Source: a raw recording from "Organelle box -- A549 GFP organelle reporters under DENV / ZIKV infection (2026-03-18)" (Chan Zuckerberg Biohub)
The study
Live human lung adenocarcinoma A549 cells, each well carrying one GFP-tagged organelle marker (six markers in all), were imaged in 3D every 6 h on a spinning-disk confocal: two uninfected wells, one Dengue-virus and one Zika-virus well per marker. The archive pairs fluorescence with label-free phase reconstructed from brightfield.

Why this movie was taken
It is one of nine Dengue fields (well C5) for ATP1B3, a plasma membrane marker; nobody chose it for what it shows, and it may be uneventful. Left: ATP1B3-GFP, the archive's maximum projection, which may not span the cells' whole depth; reduced in size, gamma 0.7, brightest parts can saturate. Right: phase, one plane of the same field. Scale 0.353 µm per pixel. Only 4 frames, at 0, 6, 12 and 18 h after the first; filming began a few hours after virus was added, dose not given. No channel reports which cells are infected. Cells can move, divide or detach unseen between frames. Contrast is fixed; bleaching, drift and focus are uncorrected. Fields of one well may overlap and are not independent replicates.

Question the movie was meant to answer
Do the level or distribution of ATP1B3-GFP, or cell shape, number and texture in phase, change over 18 h in a Dengue-exposed well, and would uninfected fields look different?

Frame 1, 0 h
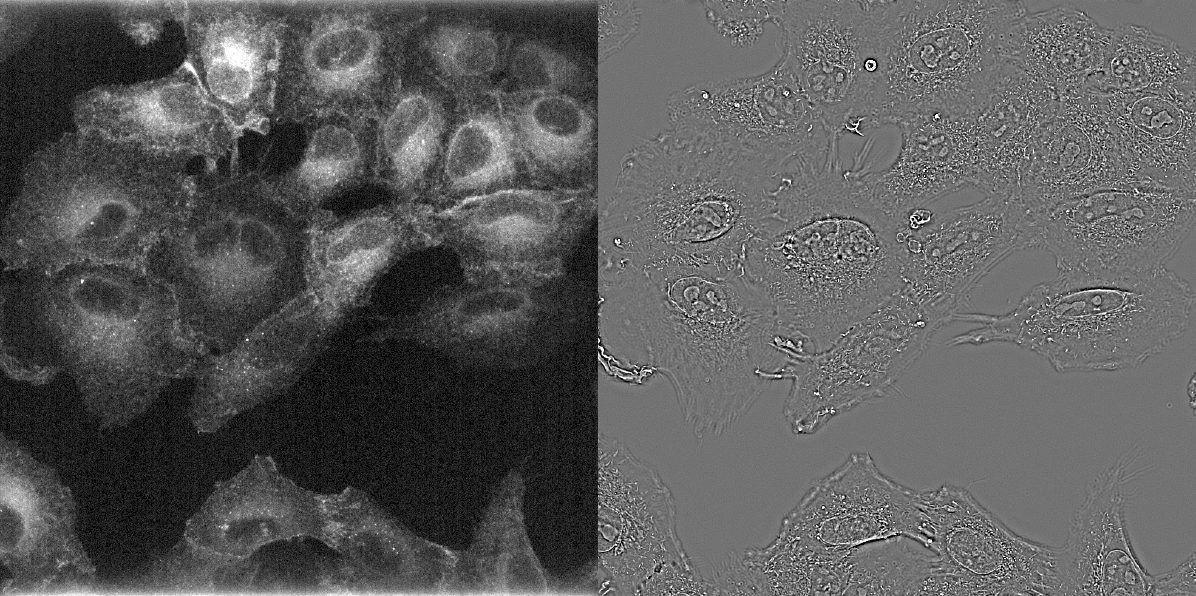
These A549 cells carry the β3 subunit of the sodium pump, ATP1B3, and its GFP tag shows where the subunit sits, not how fast the pump works. In other work, β subunits pair with the catalytic α subunit in the ER, stabilise it and let it leave through the Golgi for the plasma membrane, where the pump exports three Na⁺ for two K⁺ and so sustains ion gradients and cell volume (PMC8192048). Both stations appear occupied here: ATP1B3-GFP outlines cell margins and contacts, yet it also rims nuclei and fills a juxtanuclear haze, probably ER and Golgi pools, while scattered puncta may be endosomes or carriers. Because this is a projection, membrane above or below the nucleus may add to that haze.

Dengue replicates on remodelled ER membranes, so the experiment can ask whether infection disturbs the marker's synthesis, delivery or retention. A few hours after virus addition, the cells look healthy: most are flat and well spread, with clear nucleoli, granular cytoplasm, and thin fibres bridging gaps in an incomplete sheet. One large, dim cell has two nuclear areas divided by a thin ATP1B3 line, so it may be binucleate or have a folded nucleus. Marker level already differs between neighbours, probably through expression and cell thickness, so brightness alone cannot identify infection. Uninfected wells show the same mix of margins, nuclear rims and haze, so this is the cell line's ordinary distribution.

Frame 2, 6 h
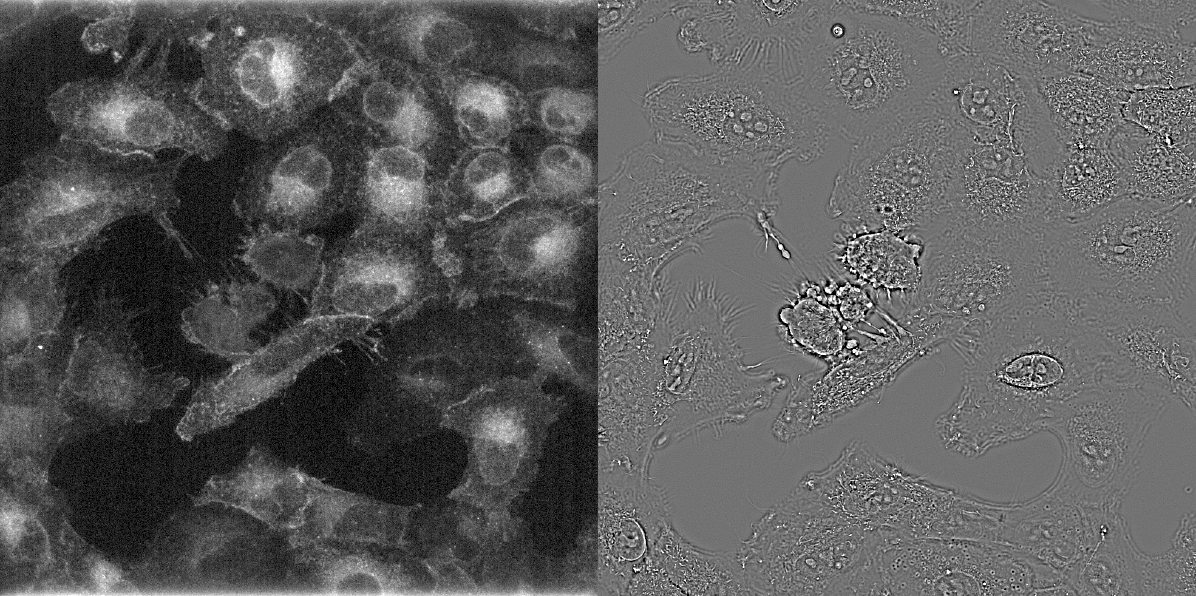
Around the large, dim cell noted earlier, the sheet has been remodelled. That cell is gone, and two smaller, similarly dim cells sit near its old site, compact and rough-edged, with fine fibres still tying them to their surroundings; one is itself split into a larger and a smaller lobe, with blebs between. They are probably its daughters, caught respreading after division, and the extra lobe could mean an uneven or multipolar division of a cell with a large or double nucleus. In other work, mitotic cells round up on retraction fibres and disperse their Golgi, which would fit ATP1B3 here marking the ruffled margins and a diffuse interior but no clear nuclear rim or juxtanuclear pool. Division itself fell between frames, so two stressed, blebbing cells, or cells that moved in, remain possible.

Neighbours have moved, opening and reshaping gaps; a spindle-shaped cell now carries ATP1B3 sharply along one edge and into finger-like protrusions. In a few cells the ATP1B3 pool beside the nucleus stands out more from the surrounding cytoplasm. The pools are no brighter overall than at 0 h and only slightly smaller (median about 116 against 136 µm²), so this is better read as thinner or emptier cytoplasm than as more protein in the ER and Golgi. Uninfected cells hold pools of similar size at this time. Most cells remain spread, with clear nucleoli, so nothing here points specifically to Dengue.

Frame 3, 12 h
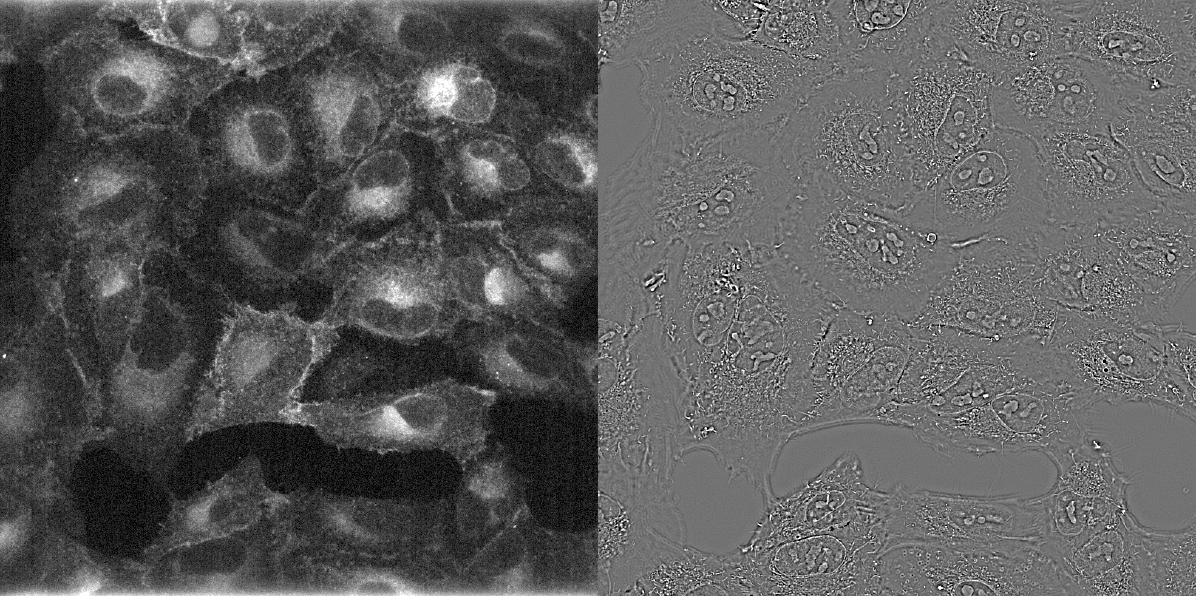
The cells have spread and closed much of the opening through the sheet, as uninfected fields also do over these hours. The two compact, rough-edged cells are no longer visible, and flat cells with clear nucleoli occupy their area, one of them similarly low in ATP1B3. With no cell remnants there, respreading after division looks more likely than death, though a 6 h gap leaves their identities open. Phase also shows granular cytoplasm in some areas almost empty of ATP1B3-GFP, so these hold low-expressing cells, not gaps.

The main change is inside the cells: ATP1B3 now sits in tighter pools against one side of the nucleus in many of them, while others stay diffuse. The typical pool has shrunk to about 88 µm², from 116 µm² at 6 h, and small pools at least three times brighter than their surroundings number about 13, up from 3. A few are brighter in absolute terms, but most have gained contrast by becoming compact. Protein may be collecting in the Golgi or nearby ER through slower export or a more condensed organelle. ATP1B3 still marks contacts and ruffled margins, so the surface pool persists and nothing suggests a complete delivery block.

Four uninfected fields at this time show broader pools (115–148 µm²) and only one or two tight ones each, while a second field of the Dengue well matches this one (90 µm²). In other work, flaviviruses, Dengue included, gather host ER into perinuclear replication compartments (PMC10754076), so an infection effect is plausible. With one Dengue well and no viral marker, well-to-well variation remains an alternative. In phase, one cell beside the remaining gap has a few small, dark, round inclusions next to its nucleus.

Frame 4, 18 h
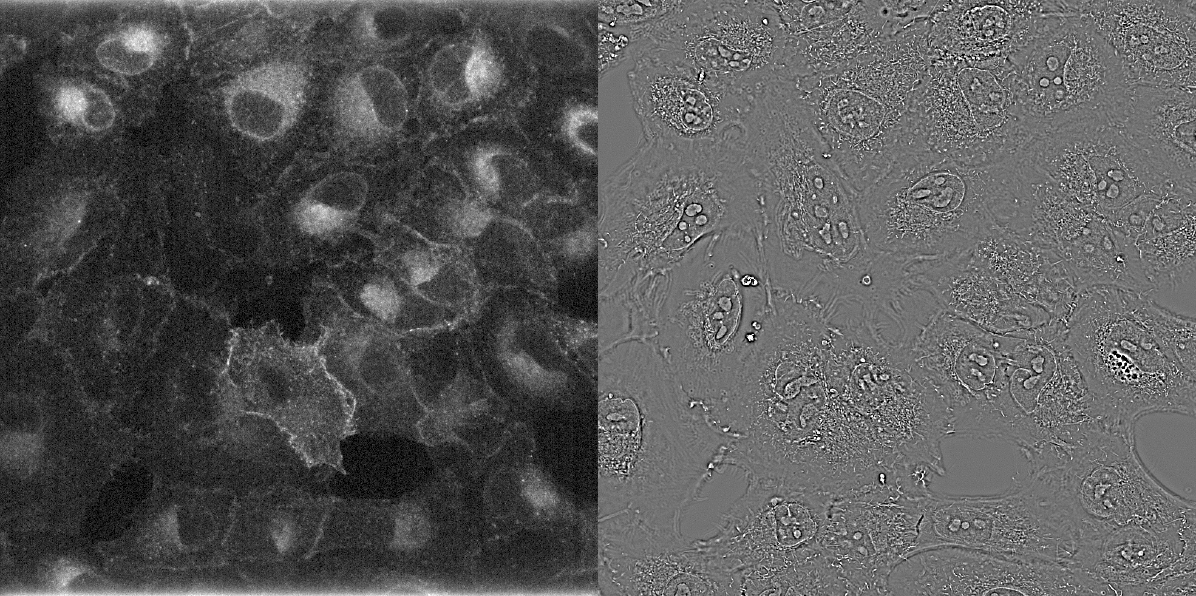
The sheet keeps closing: cells have spread into the large opening, leaving only small gaps, and most retain clear nucleoli and granular cytoplasm. A few rounded particles lie among them, but there is no widespread rounding or cell loss.

ATP1B3 has now dimmed across the sheet. Its mean level over cell-covered area is about a quarter lower than at 12 h and 40% lower than at 0 h; contacts and most juxtanuclear pools have faded together. A second field of the same well loses about 30% from 0 h, but four uninfected fields only about 7–17%, so bleaching alone is a poor explanation unless this well was treated differently. Less pump subunit per cell, thinner spreading or more low-expressing cells could all contribute.

Many cells still hold a compact pool against a flattened or indented nuclear side. Pools remain small, about 99 µm² against 127–155 µm² in uninfected fields, although uninfected nuclei can also be flattened beside a pool, so the indentation itself is not a sign of infection. In other work, flavivirus-remodelled ER gathers beside the nucleus (PMC10754076), but a condensed Golgi could look the same. One ruffled cell instead carries ATP1B3 mostly at its surface and little beside its nucleus, so its pump subunit probably still reaches the membrane; uninfected wells contain ruffled, surface-rich cells too.

One cell now has a cluster of larger, dark, round inclusions near its nucleus, where a cell at the same place had only a few small ones at 12 h. If it is the same cell, lipid droplets or vacuoles have accumulated within 6 h; uninfected fields contain cells with similar, mostly finer granules.

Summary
In A549 cells, ATP1B3 is the sodium pump's β3 subunit. From other work, it pairs with the α subunit in the ER and passes through the Golgi to the plasma membrane, where the pump maintains ion gradients and cell volume (PMC8192048). At 0 h, ATP1B3-GFP appeared along this whole route, at nuclear rims, in juxtanuclear haze and at cell margins and contacts. By 6 h, a few pools stood out more from the cytoplasm without being brighter overall. Near the site of a large, dim cell lay two compact, similarly dim cells, one of them lobed, probably daughters respreading, although division was not seen. By 12 h, neither compact cell was recognisable, flat cells occupied their area, and juxtanuclear pools had tightened in many cells. At 18 h, pools remained compact, some against indented nuclei, but ATP1B3 had dimmed across the sheet, at contacts and pools alike. One ruffled cell still carried ATP1B3 mainly at its surface. Meanwhile, the cells migrated, spread and largely closed the gaps, with no widespread rounding or loss.

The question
Both level and distribution change, and uninfected fields differ in degree. Distribution: the typical juxtanuclear pool shrinks from about 136 µm² at 0 h to 88 µm² at 12 h and 99 µm² at 18 h. A second Dengue field follows the same course (129, 90 and 104 µm²), while pools in four uninfected fields, from two wells, stay at 115–155 µm² from 12 h. Small, high-contrast pools number about 13 and 9 here at 12 and 18 h, against 0–5 per uninfected field; the second Dengue field already had several at 0 h. Level: ATP1B3-GFP over covered area falls about 40% by 18 h, and about 30% in the second Dengue field, against roughly 7–17% in uninfected fields, so bleaching alone does not explain it unless wells were handled differently. Cell shape and texture: cells spread into gaps, with mostly normal nucleoli and granularity and no clear cytopathic effect, and uninfected sheets close in the same way. Migration across the field edge prevents a reliable cell count.

The tightening fits Dengue gathering perinuclear ER, which other work sees in live infected cells: a Dengue protease reporter responds from about 8 h after infection while ER signal rises (PMC9640912). Even so, all Dengue fields come from one well, infected cells are unmarked, and initial density differed, so a well effect is not excluded. Compact pools, flattened nuclei and ruffled cells each also occur in uninfected wells; what differs is how common and how small the pools are.

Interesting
1. Compact ATP1B3 pools become common by 12 h and persist at 18 h, more so than in uninfected fields. Pump subunits may be retained in remodelled ER or a condensed Golgi. The difference is consistent in the two Dengue fields examined; its cause is uncertain. Staining for dsRNA, Dengue NS3, calnexin and GM130 in replicate infected and uninfected wells would identify the compartment and any link to infection.

2. ATP1B3 dims at 18 h in both Dengue fields, more than in uninfected ones. Reduced synthesis, faster turnover, or thinner spreading could do this. Confidence is moderate, because there is one Dengue well. Total ATP1B3 by blot, with surface labelling of the pump and a viral stain in the same cells, would separate them.

3. One cell gathers dark, round inclusions beside its nucleus at 18 h, where a cell at the same place had a few small ones at 12 h. They could be lipid droplets, which Dengue infection increases in other work (PMC2760139), or vacuoles. Another Dengue field has a similar cell, but uninfected fields contain cells with comparable, mostly finer granules, so confidence in a viral link is low; neutral-lipid and lysosome dyes with a viral stain would test it.

